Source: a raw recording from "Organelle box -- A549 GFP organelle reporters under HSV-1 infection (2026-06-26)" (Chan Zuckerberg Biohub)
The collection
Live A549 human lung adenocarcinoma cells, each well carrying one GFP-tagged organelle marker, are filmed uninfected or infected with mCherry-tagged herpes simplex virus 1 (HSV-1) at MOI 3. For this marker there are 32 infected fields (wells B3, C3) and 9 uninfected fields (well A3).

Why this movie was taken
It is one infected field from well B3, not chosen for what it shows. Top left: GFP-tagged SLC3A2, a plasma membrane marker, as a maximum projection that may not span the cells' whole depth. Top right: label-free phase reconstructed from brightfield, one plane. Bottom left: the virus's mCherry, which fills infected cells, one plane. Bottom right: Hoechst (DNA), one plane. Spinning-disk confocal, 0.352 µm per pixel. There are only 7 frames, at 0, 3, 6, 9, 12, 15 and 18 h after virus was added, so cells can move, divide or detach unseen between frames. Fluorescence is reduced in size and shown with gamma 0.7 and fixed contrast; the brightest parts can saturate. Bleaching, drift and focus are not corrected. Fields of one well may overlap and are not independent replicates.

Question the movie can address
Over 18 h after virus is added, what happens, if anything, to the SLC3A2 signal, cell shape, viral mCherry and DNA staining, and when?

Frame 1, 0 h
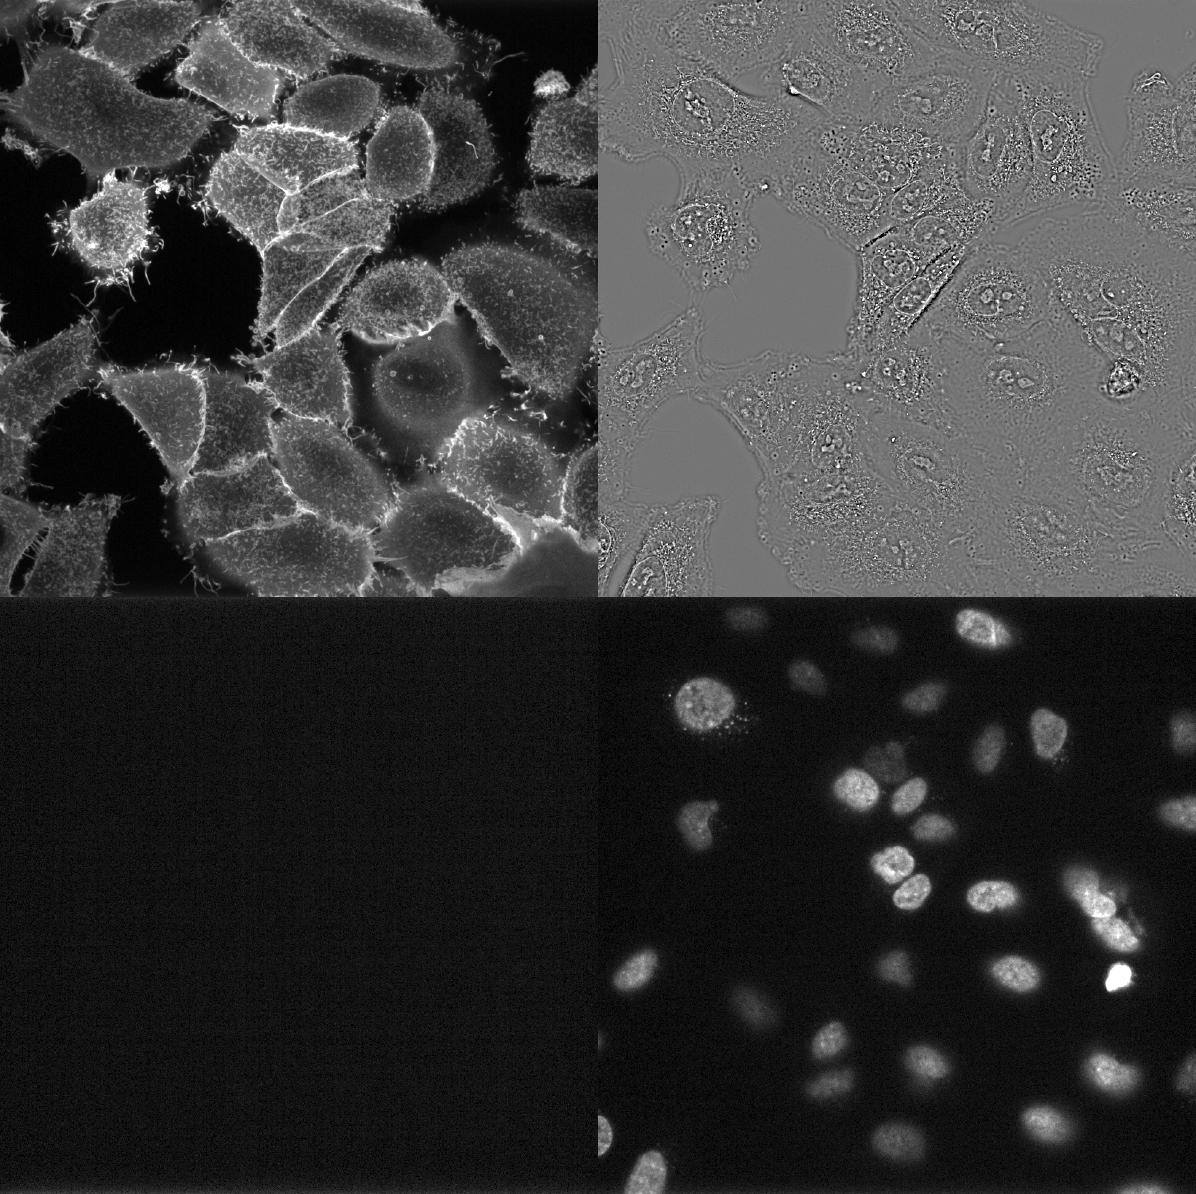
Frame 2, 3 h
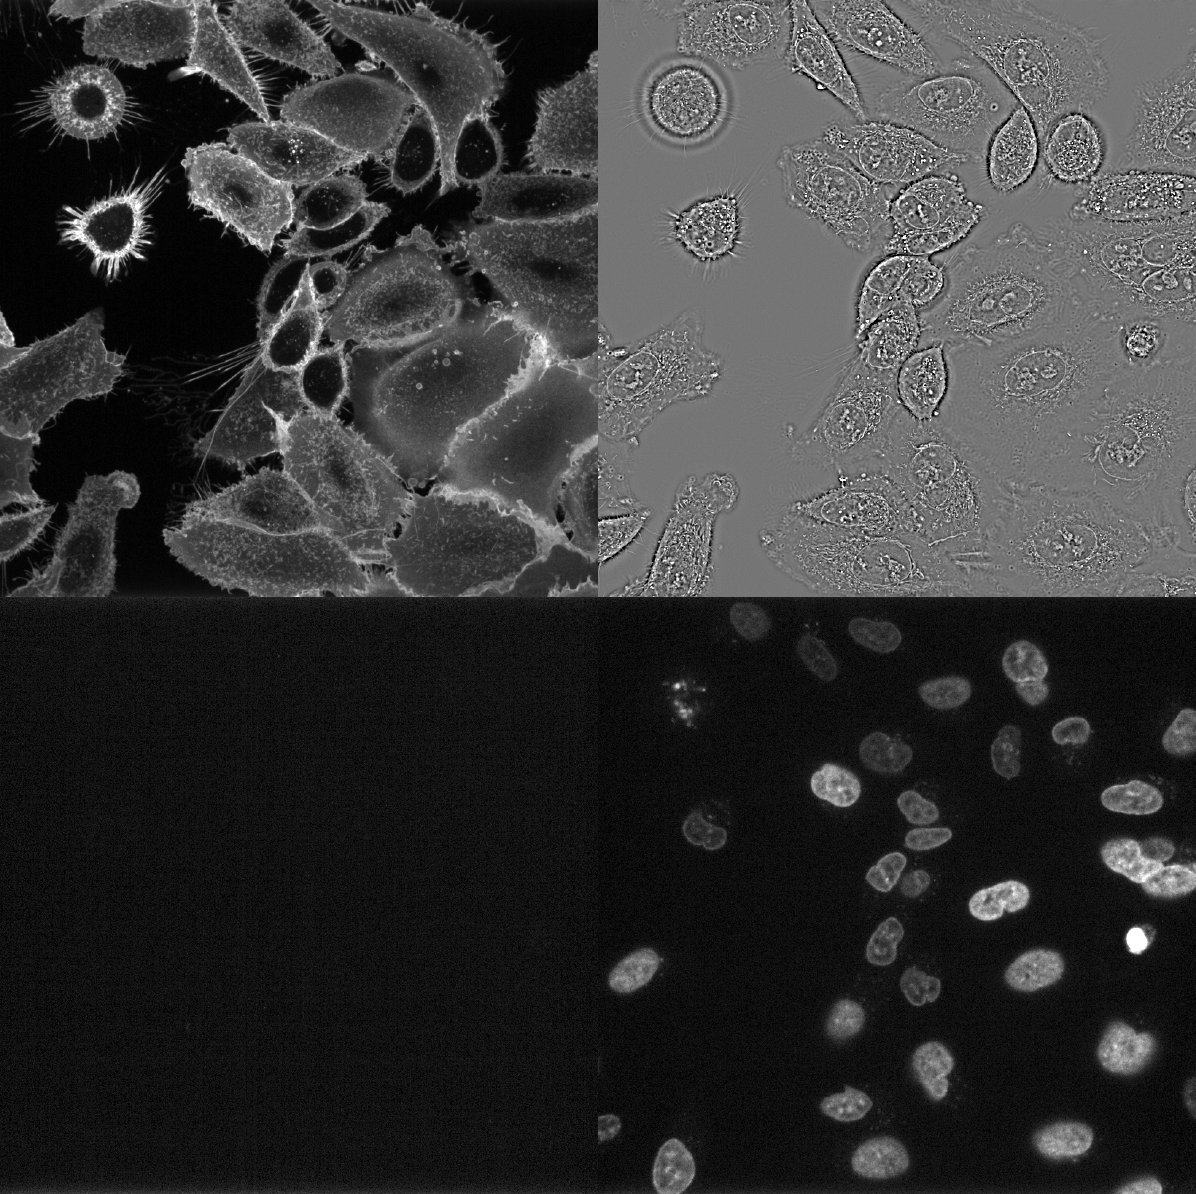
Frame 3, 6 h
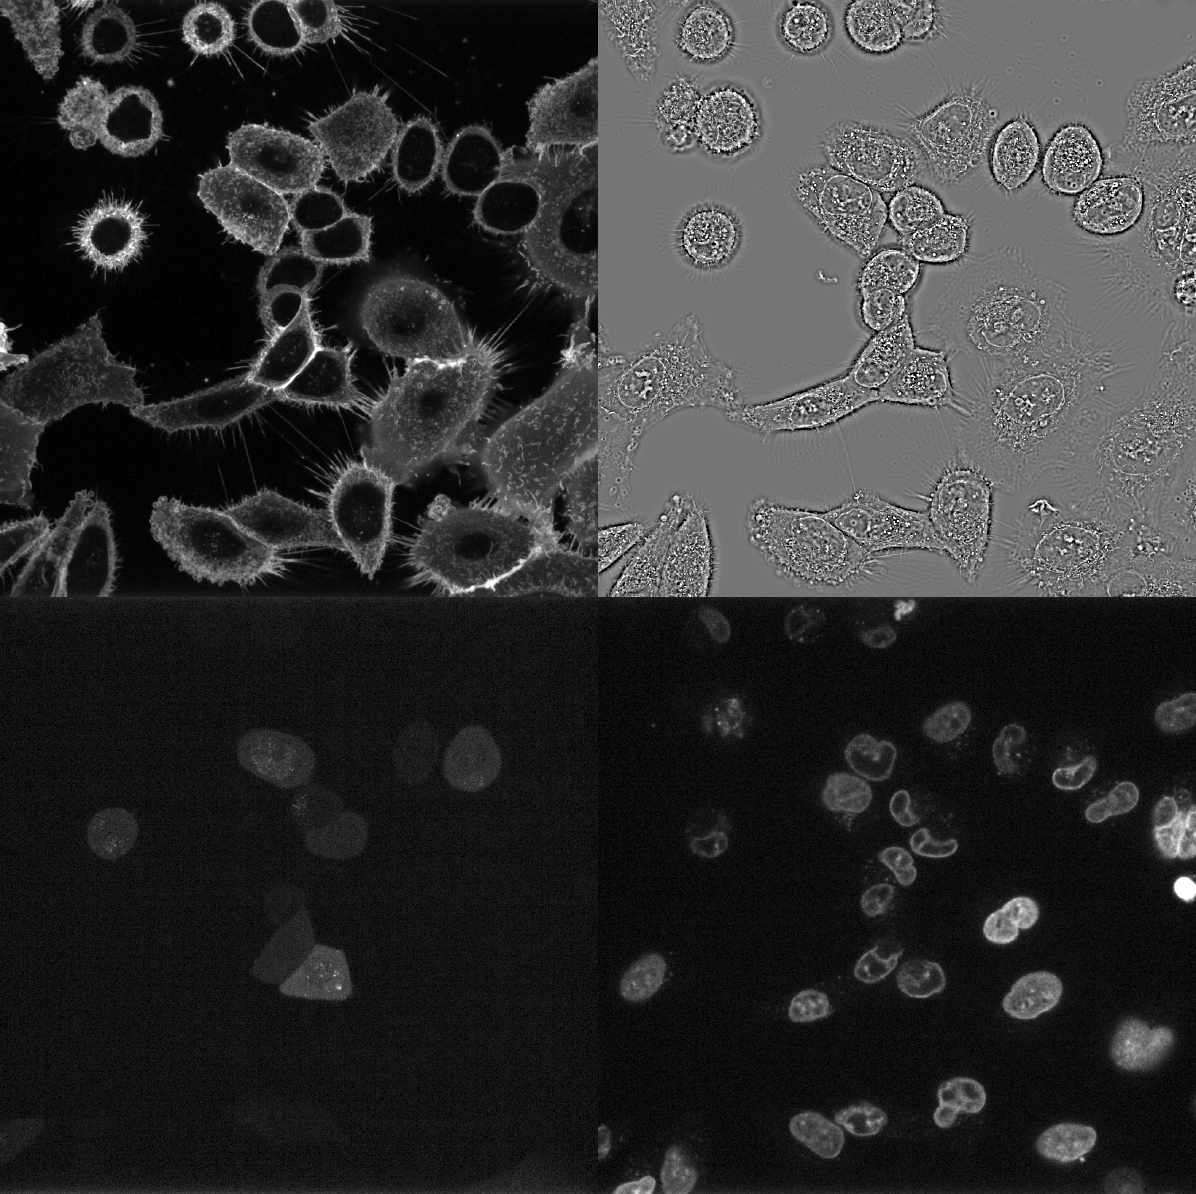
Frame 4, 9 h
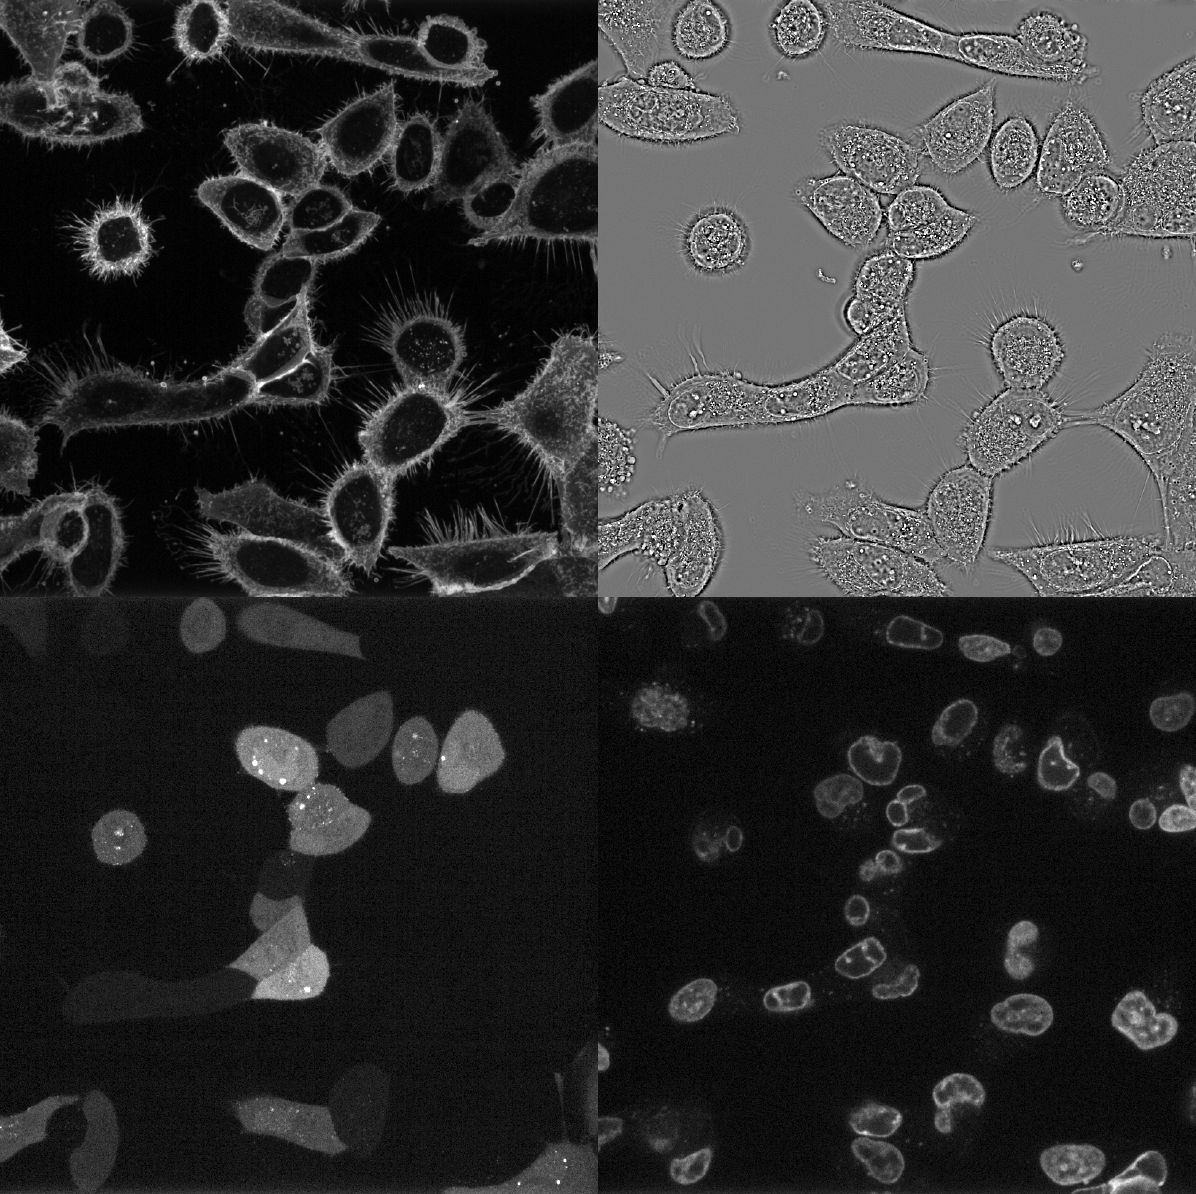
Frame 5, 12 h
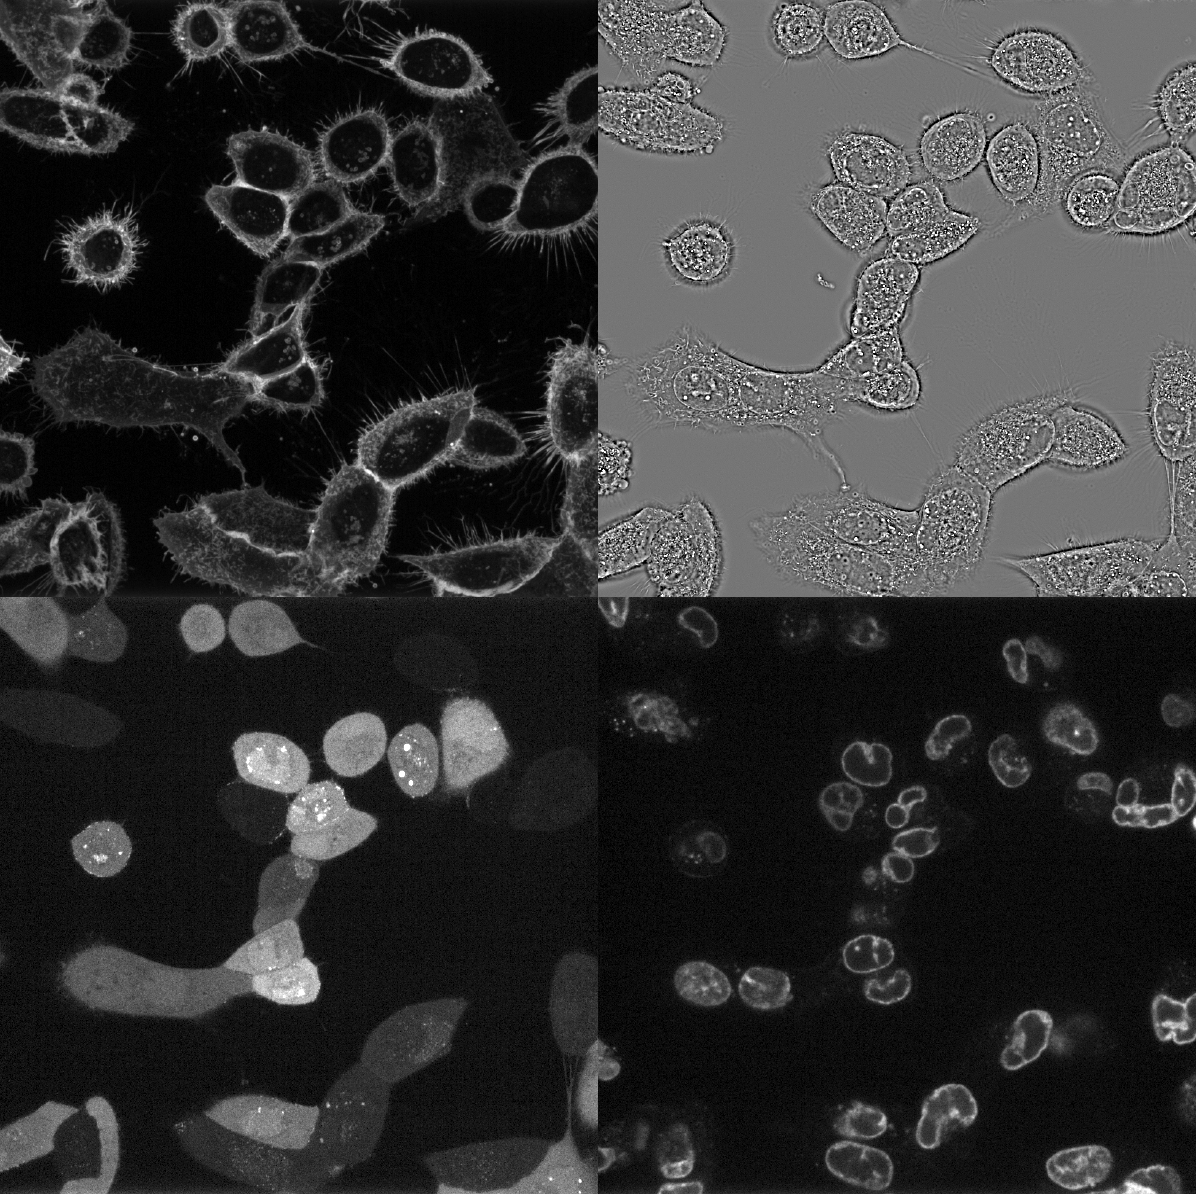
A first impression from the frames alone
Cells contract before any viral reporter is detectable. Several cells retract into compact, fibre-trailing shapes by 3 h while mCherry is still at background. Some of them are among the first mCherry-positive cells at 6 h, but two central cells contract by 9 h without detectable reporter. The notes report that other infected fields shrink similarly while uninfected fields fill in. SLC3A2 still marks contacts as the cells lose area, so loss of the marker does not precede the shape change. Entry, tegument or immediate-early signalling, or a soluble factor in the inoculum, could raise contractility or weaken adhesion. Not all cells respond together, which could reflect viral dose or cell state.

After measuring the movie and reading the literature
Infected cells shrink before the viral reporter glows
Within three hours of adding herpes virus, some lung cells round up while the red viral reporter is still undetectable, but whether the virus has already begun making its own proteins in those cells could not be tested here.

The tests that would settle the cause cannot be run on these movies: there is no immediate-early reporter, inactivated virus, mock inoculum or expression block. What follows establishes order, not mechanism.

Some A549 cells given HSV-1 become compact before its mCherry can be seen. In the main field, central cells pull in by 3 h, leave fibres and grow tall enough that the SLC3A2 projection looks hollow; SLC3A2 still outlines their contacts. GFP-covered area falls from 0.80 to 0.71 to 0.49 by 6 h, and phase texture falls with it, so projection alone does not explain it.

Across four infected fields, 26 of 90 scored nuclei sit in compact cells at 3 h, and 25 of those 26 are reporter-negative; uninfected fields have 1 of 29 compact. The reporter test finds a faint positive in C_3_5, so dim signal is not simply missed. Three main-field nuclei were already in compact cells at 0 h, and of three outlined cells one kept 91% of its area, so compact does not always mean newly shrunken. Net area loss in the other infected fields starts only after 3 h; GFP area even rises slightly first in two. Both uninfected fields fill in by later frames, but they share one well.

Compact, negative cells at 3 h more often turned red by 6 h: 15/21 versus 10/42 spread cells. The main field supplies most of this. Without it the counts are 5/10 versus 8/33, not significant at this cut, and later intervals are marginal or null. Tall cells also fill more of the single mCherry plane, which may help them cross threshold. The order is not strict: ten positive cells score as spread at 6 h.

The likeliest reading is that these cells were already infected and the reporter lags. A published dual-colour HSV-1 at the same MOI shows ICP0 from 2-3 h and gC-mCherry later, in fibroblasts. I sought an independent sign of infection in Hoechst hollowing, but it followed focus and lost significance after correction. Entry or tegument signalling, and an inoculum factor, remain possible.

Rounding itself is the classic HSV-1 cytopathic effect. Published onset is often later: 8-10 h in HeLa, late reporter stages in fibroblasts, and dependent on late translation in another fibroblast study. What may be new is modest: rounding as early as 3 h in these A549 fields, ahead of this reporter, seen in the same live cells.

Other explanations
(1) Entry, tegument or receptor signalling contracts cells before any new viral gene expression. About 12%. For: onset by 3 h. Against: only 26/90 are compact at 3 h and the number grows to 64/93 by 9 h, which suits asynchronous progression better; not excluded.
(2) Soluble inoculum factor, toxicity or well effect. About 9%. For: no mock inoculum is described; controls are one other well. Against: uneven response within a field, and in main compact cells are mostly the next reporter-positive ones (10/11 vs 2/9); weak outside main.
(3) Mitosis, ordinary retraction, or cells compact from the start. About 2% as the main cause. For: at least two compact control cells are mitotic; 3 nuclei in main were in compact cells at 0 h. Against: 4/91 compact at 0 h to 26/90 at 3 h, versus 1/27 and 1/29 in controls.
(4) Focus, projection or bleaching. About 2% for the contraction. For: the hollow GFP interior reflects tall cells outside the projected depth; 0 h lamellae are dim. Against: phase area also falls in all four infected fields, edges retract leaving fibres, and controls gain area under the same imaging.

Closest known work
NEAREST: PMC7948757 (passages opened): HSV-1 eYFP-ICP0/gC-mCherry in HFF, MOI 3. Same: asynchronous infection, ICP0 signal from 2-3 hpi, later gC-mCherry, cells rounded in stages 3-4 with morphology changes initiated in stage 2. Left as new: A549, rounding by 3 h before a reporter of unknown class, followed in the same live cells.
PMC6249643 (passages opened): HSV-1-GFP (CMV promoter, MOI 10) in HeLa, CPE from 8-10 h; early contraction near 100 min is reported for vaccinia, not HSV.
PMC10374626 (passages opened): single-cell HSV-1 states; a later subpopulation is smaller and rounder, in fixed HeLa; no contraction timing.
PMC10317221 (passages opened): rounding is classical HSV-1 CPE; a late-translation-defective Δ22 virus lacks it in HFFF. That ties CPE to late protein synthesis there, which counts against a general early trigger.
PMC2882321 (passages opened): ICP0 enters the cytoplasm in the early phase; its title reports microtubule dismantling, a candidate route only.
PMC10385634 (abstract only): ICP4-linked Rap1b activation early in infection.
PMC6570482 (opened): no match to the morphology words searched.

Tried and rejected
Hoechst ring index as an independent infection marker: rejected, follows focus. Watershed cell areas: leaked between cells; replaced by phase compactness and three hand outlines. Row/column-median mCherry correction: distorted values once cells were bright; replaced by fixed-pattern subtraction and local background. Blurred high-gain mCherry at 3 h: nothing in main, two faint patches in C_3_5. Folders already decoded but not among my five opened movies were not analysed. Not run: hand-checking the nearest-nucleus links, and a forecast corrected for cell thickness. Searches for inactivated-virus or entry-driven rounding gave no direct test.

